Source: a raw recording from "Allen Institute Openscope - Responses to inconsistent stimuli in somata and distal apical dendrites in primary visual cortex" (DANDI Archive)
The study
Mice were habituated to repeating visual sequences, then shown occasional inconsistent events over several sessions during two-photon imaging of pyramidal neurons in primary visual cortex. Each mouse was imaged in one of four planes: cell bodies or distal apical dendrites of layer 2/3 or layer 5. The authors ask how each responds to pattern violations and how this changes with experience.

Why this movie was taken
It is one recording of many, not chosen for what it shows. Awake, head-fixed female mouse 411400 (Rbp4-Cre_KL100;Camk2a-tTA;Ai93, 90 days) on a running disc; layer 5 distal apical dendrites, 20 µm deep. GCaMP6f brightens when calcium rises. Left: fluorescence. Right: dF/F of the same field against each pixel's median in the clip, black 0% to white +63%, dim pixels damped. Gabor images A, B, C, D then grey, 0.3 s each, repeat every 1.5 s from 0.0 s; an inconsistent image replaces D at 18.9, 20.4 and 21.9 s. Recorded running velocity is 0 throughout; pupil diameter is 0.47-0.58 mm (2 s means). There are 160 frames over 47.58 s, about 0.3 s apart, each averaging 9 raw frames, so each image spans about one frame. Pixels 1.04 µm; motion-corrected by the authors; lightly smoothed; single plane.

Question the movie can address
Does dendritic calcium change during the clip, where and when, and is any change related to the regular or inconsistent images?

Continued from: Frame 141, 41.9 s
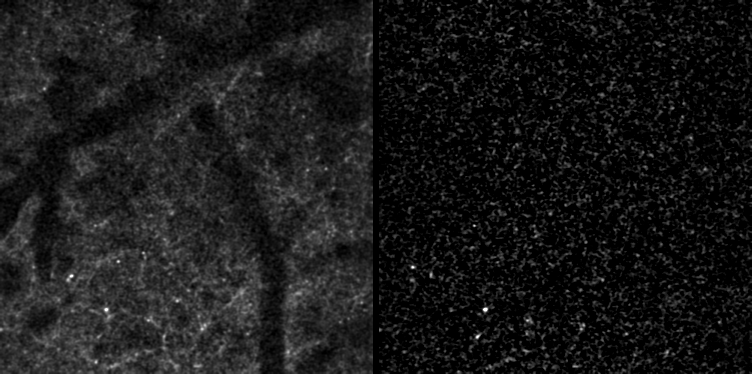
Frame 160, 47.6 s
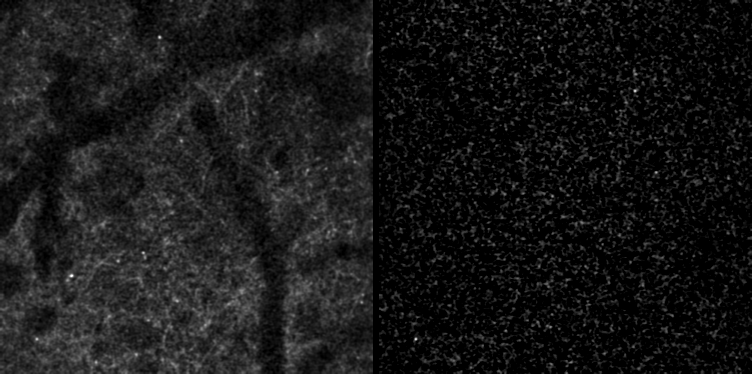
The tufts produce one more branch event and then fall silent to the end of the clip. At 44.0 s a thin shaft near one end of the large vessel lights along its length, together with a short process at the field's edge beyond that vessel; both are much dimmer by 44.3 s. The shaft is the one that lit at 27.5 s, so another dendrite has been active twice. From about 45 s onward no shaft or branch cluster rises.

The punctum between the vessels is still bright at 42.8 s, lost at 43.7 s and raised again at 44.3 s, while a constant bright punctum nearby stays in focus. That favours locally raised calcium in a spine or small branch. Two distant puncta are raised between 43.4 and 44.9 s, then fade.

Across the clip, dendritic calcium is sparse and intermittent, and the same sets of branches fire repeatedly. Frames with branch-sized signals were commoner at C, D and grey (10 or 11 of 32 each) than at A and B (4 or 5 of 32), but this is near what chance allows. The whole field also brightens slightly at B and dims in grey in every stretch of the clip; dark vessels do so as much as the mesh, so stray screen light is likelier than calcium. No clear lock to the images or violations emerges, though three violations cannot exclude weak responses.

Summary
Layer 5 pyramidal neurons extend apical tufts into layer 1, where, from other work, feedback inputs meet dendritic calcium channels, NMDA receptors and backpropagating spikes. Here the GCaMP6f-filled tufts were near baseline most of the time, as at 0.0, 38.6 and 47.6 s, with brief, sparse calcium events between.

Small groups lit at 3.6, 4.2 and 5.1 s, a beaded row at 9.6-12.0 and 13.5-14.7 s, a cluster at 12.3 s and a forked dendrite at 15.6 s. The tufts were quiet around the three violations, apart from a short process at 21.2 s. The most extensive signals came later: two or three groups in turn around the smaller vessel's tip at 26.0-26.6 s, then 32.3, 39.8-40.1 and 41.6 s, with a last shaft at 44.0 s. Such shared filling suggests dendritic spikes or backpropagating bursts in one or a few neurons; in mouse V1, branches of one layer 5 tuft are nearly always active together (PMC6974354).

The same branches came back. Those of 3.6 s lit again at 33.8 s, the shafts of 4.2 s lit at 32.3 and 41.6 s, and the shaft of 27.5 s lit at 44.0 s. The fine mesh and vessel pattern showed no detectable change through the large events, so these are calcium rises in place. Most fell to a fifth or a half within 0.3 s and were gone by 0.6-0.9 s.

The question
The movie answers this partly. Dendritic calcium does change, locally and briefly, in recurring sets of branches.

It gives no clear relation to the images. Several events began or peaked between B and D (3.6, 15.6, 26.0-26.3, 32.3, 39.8, 44.0 s), and branch-sized signals were somewhat commoner at C, D and grey than at A and B, but this is near chance, and any one set of branches stayed silent in nearly all sequences. The whole field brightened slightly at B and dimmed in grey. Because vessels, which hold no indicator, changed as much as the mesh, this is probably light from the screen; in another mouse (433451) the sequence-locked signal scaled with the mesh, as calcium should.

No large response followed the violations: 4 of 16 frames between 18.8 and 23.4 s held any branch-sized signal, against about half before and after. The later events began about 4 s or more after the last violation. Three violations and 0.3 s averaging leave weak or delayed effects untested.

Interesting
1. The same branch sets fired again after gaps of about 9 to 30 s. I am confident of the recurrence in place, less so that each set is one neuron. Sparse labelling, or longer recordings with branches grouped by correlation and traced in a volume, would test it.

2. At 26.0, 26.3 and 26.6 s different branches peaked one frame apart, the first set fading as the next rose. This could be neurons recruited in turn by a common feedback input, or chance overlap. Confidence in the order is high, in the cause low. Faster imaging of many labelled tufts, with layer 1 axons silenced, would separate these.

3. Large events lost signal at two rates: about half was left after one frame at 26.3 and 39.8 s, about a fifth at 12.3, 32.3 and 41.6 s. Spiking may have lasted longer or begun later in the frame in the first group. Moderately unsure, because 0.3 s averaging hides the burst; the raw 30 Hz frames with paired trunk imaging would test it.

4. A punctum between the vessels stayed raised from 41.3 to 43.4 s and rose again at 44.3 s, without a lit shaft. It may be a spine or small branch with repeated input; confidence is low. Faster, higher-resolution imaging with glutamate and calcium sensors would test it.

